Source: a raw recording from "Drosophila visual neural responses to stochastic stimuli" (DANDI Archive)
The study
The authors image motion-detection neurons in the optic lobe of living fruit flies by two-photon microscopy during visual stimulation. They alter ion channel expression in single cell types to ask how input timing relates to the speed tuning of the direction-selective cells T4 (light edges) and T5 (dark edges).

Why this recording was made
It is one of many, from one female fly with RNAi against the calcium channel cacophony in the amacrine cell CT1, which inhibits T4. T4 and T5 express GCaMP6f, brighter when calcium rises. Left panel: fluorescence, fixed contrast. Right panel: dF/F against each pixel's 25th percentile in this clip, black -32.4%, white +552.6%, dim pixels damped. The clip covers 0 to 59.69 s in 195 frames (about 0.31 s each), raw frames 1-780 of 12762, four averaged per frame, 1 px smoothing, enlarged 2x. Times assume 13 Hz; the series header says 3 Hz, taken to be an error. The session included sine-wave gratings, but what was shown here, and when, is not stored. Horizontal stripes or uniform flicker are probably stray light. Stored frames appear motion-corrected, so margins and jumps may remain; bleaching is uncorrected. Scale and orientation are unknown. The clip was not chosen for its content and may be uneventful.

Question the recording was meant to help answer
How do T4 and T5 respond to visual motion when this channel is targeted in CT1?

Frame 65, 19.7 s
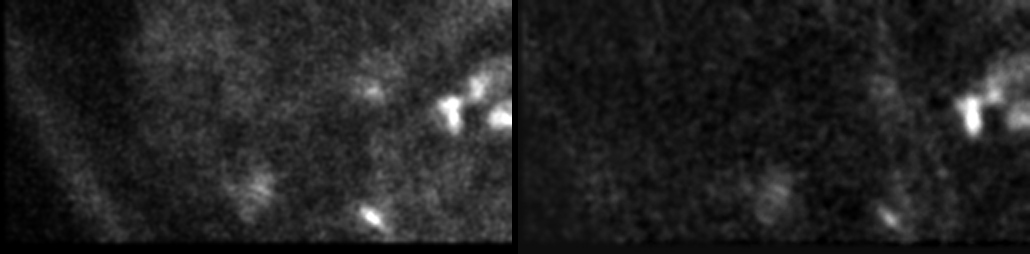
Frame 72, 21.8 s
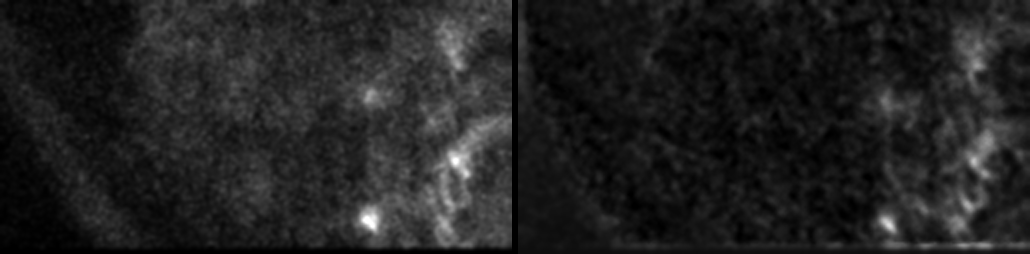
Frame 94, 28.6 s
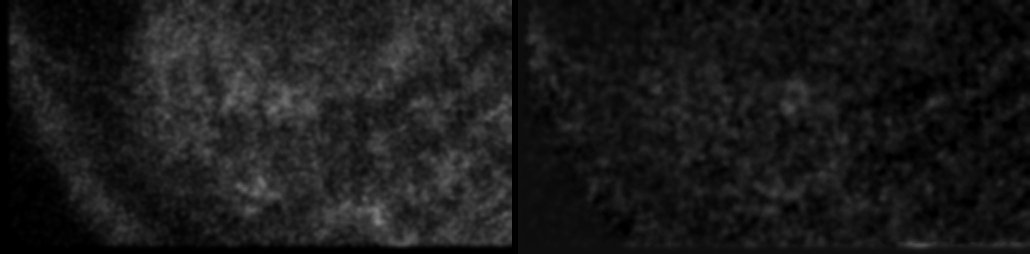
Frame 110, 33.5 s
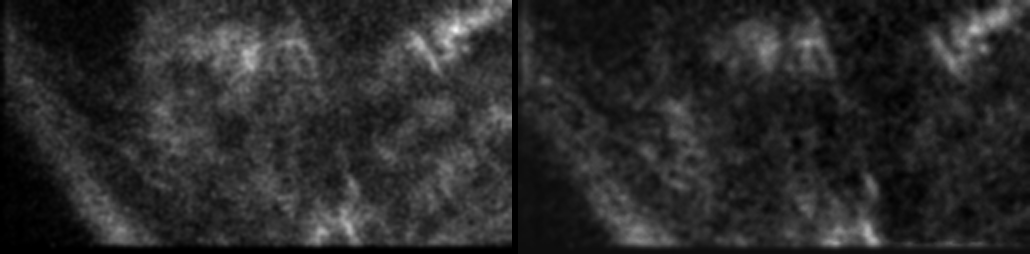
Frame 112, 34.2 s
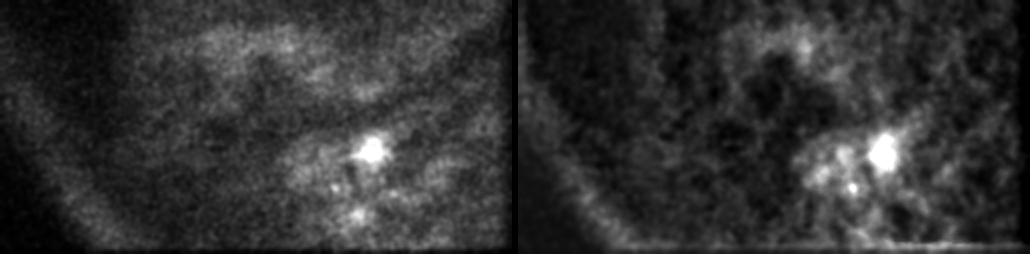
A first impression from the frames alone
Lingering activity follows only the sweeps that recruit the outer strip. Frames: after the strip-recruiting sweep near 12 s, fixed T4/T5 processes stay active for about ten seconds, until the next sweep. These are the compact border process, the gap-margin process and the T-shaped neurite. After the strip-recruiting sweep near 35 s, activity again persists until about 44.6 s. After the strip-less sweeps near 24 and 46 s the field is almost silent, apart from faint patches, until about 32 s and 56 s. The quiet after the clip's opening response fits too, if that patch was the end of a strip-less sweep. Known: T4 and T5 respond to light and dark edges respectively. Inference: an edge of one polarity may leave the screen in a luminance state (for example bright, or textured) in which some cells keep being driven, and the opposite edge resets it. An intrinsic after-activity specific to one pathway is the alternative. The notes describe the persistence piece by piece but do not link it to sweep type. Only two sweeps of each kind are present.

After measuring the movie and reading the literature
Motion cells reactivate while screen seems bright
In one fly, motion-detecting cells lit up again in bursts during both ten-second periods when the screen was apparently bright and were nearly silent in the three dark ones; of five other flies one unmanipulated control did the same, one did so weakly, and three did not.

What could not be tested comes first: no stimulus log, eye position or cell labels exist here, and the source paper could not be opened.

The reader saw that activity between sweeps follows only sweeps that light up the outer strip. In this fly that holds for 2 of 2 such sweeps and against 2 of 2 strip-less ones; the quiet opening interval also fits.

Part of the contrast is not neural. Outside the brain the signal about triples after each strip-recruiting sweep and returns with each strip-less one. All six movies step in phase. The simplest reading is stray display light: a light edge leaves the screen bright and a dark edge darkens it. The strip responds to light sweeps only in 3 of 3 measured flies, as T4 dendrites should. In rec_15983063 the plateau is background alone.

After subtraction, local activity in this fly remains: 2.1 and 6.2% of pixels in the bright intervals against 0.0, 0.4 and 0.06% in the dark ones, in the same order at three thresholds and with row-wise background. It is mostly not lingering. Of 17 late patches, 16 reach a low before rising to a new peak; one, the T-shaped process after the second light sweep, stays on throughout. The peaks are bunched: all six patches of the first interval at 20.0 s, ten of eleven in the second near 37 or 41 s. Bunching points to a common trigger rather than to independent cells. At 39-45 s a strip spot, a neurite and a lobula-plate cluster brighten together, suggesting T4, but a distant spot correlates with the strip just as well.

Repetition is weak. Of five other flies, one CT1-driver control shows it clearly, one CacRNAi fly strongly in the first bright interval and weakly in the second, one CacRNAi fly not at all, and the two slo controls show none or the reverse. The knockdown is thus not needed; an effect of the CT1-driver background is not excluded.

A shared hidden stimulus gets little support, since activity in main does not match the other flies in time, though their fields of view differ. Retinal movement is a natural candidate: sub-degree saccades drive wide-field motion neurons under a stationary grating, but the response under a uniform screen is weak and reversed, so lit borders or texture would be needed. The nearest paper opened, PMC13211874, uses the same kind of edge stimulus and reports T4 flash responses, without these late bursts in the passages read.

This is a real observation in one fly with a largely ordinary setting: the edge protocol explains the two interval types, and the cause of the bursts is open. The log, eye tracking and the other 94% of this recording would decide it.

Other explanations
1. Stray light alone: explains the plateau in rec_15983063 and much of the mean; excluded for the patches. 2. Slow decay or after-discharge: against, 16 of 17 patches; for, the T-shaped process in the second interval; about 10% as the main cause. 3. Unlogged local stimuli: bunched peaks would fit. Against, main activity does not match other flies on the same clock: r=-0.21, -0.14, -0.34 (first interval) and -0.12, 0.32, -0.24 (second), none beyond circular shifts. The 0.32 (rec_15983066, with bursts near 37 s in both) and differing fields of view keep this open; about 20%. 4. Independent intrinsic activity of single cells: bunched peaks speak against; about 10%. 5. CT1 knockdown: against, present in the unmanipulated CT1-driver control, absent in 1 of 3 CacRNAi flies including main. But the 3 flies that show it all carry the CT1 driver and neither slo control shows it, so a driver-background effect is not excluded. 6. Brain motion or registration: margin change against activity r=-0.08, -0.11 (crude); residual shifts mostly under 1 px with excursions near 22, 34, 37 and 46 s, so the 37 s bunch is the least safe. 7. Chance: only two bright intervals.

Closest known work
Nearest opened: PMC13211874. Same: T4/T5 imaging that starts with ON and OFF edges in four directions, and T4 responses to full-field light onset, enlarged by C2/C3 block. Differs: 5-s flashes, C2/C3 not CT1; late bunched reactivation on a static bright screen is not in the passages read. PMC10103069 (opened): spontaneous sub-degree retinal saccades drive HS/VS cells under a stationary grating; under a uniform screen the response is weak and opposite in sign, which counts against the eye-movement account unless borders or texture were visible, and darkness gave larger saccades in flight. PMC8371135 (opened): T5 contrast opponency through Tm2, Tm9 and CT1; nothing on this in passages read. PMC5582866 (abstract only): T4 is ON-, T5 OFF-selective. Left as new: only the bright-state bursts, in main and clearly in 1 of 5 other flies.

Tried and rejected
Mean dF/F as the measure (background step). Knockdown-specific effect (other movies). Decay from the sweep, for 16 of 17 patches. My first windows were unequally late after the sweeps; matched windows gave the same order in main. My first report said 'mostly different places' and 'sporadic' cells; the T-shaped process and the spot at (186,45) are active in both intervals, and peaks are bunched. Processing: I used display pixels (8-bit, one contrast, brightest pixels clipped), 4-frame averages and 1 px smoothing. Averaging hides events under 0.3 s but cannot create 3-10 s patches; a 25th-percentile baseline affects the dF/F panel only, and my test used the fluorescence panel with a dark-interval reference, which could raise bright values if background were uneven; row-wise subtraction did not change the order. The clip is raw frames 1-780 of 12762, about 6%, so the pattern may not last. Black correction margins affect rec_15982931's first window (coverage 0.85; negative pixels 0.89%).

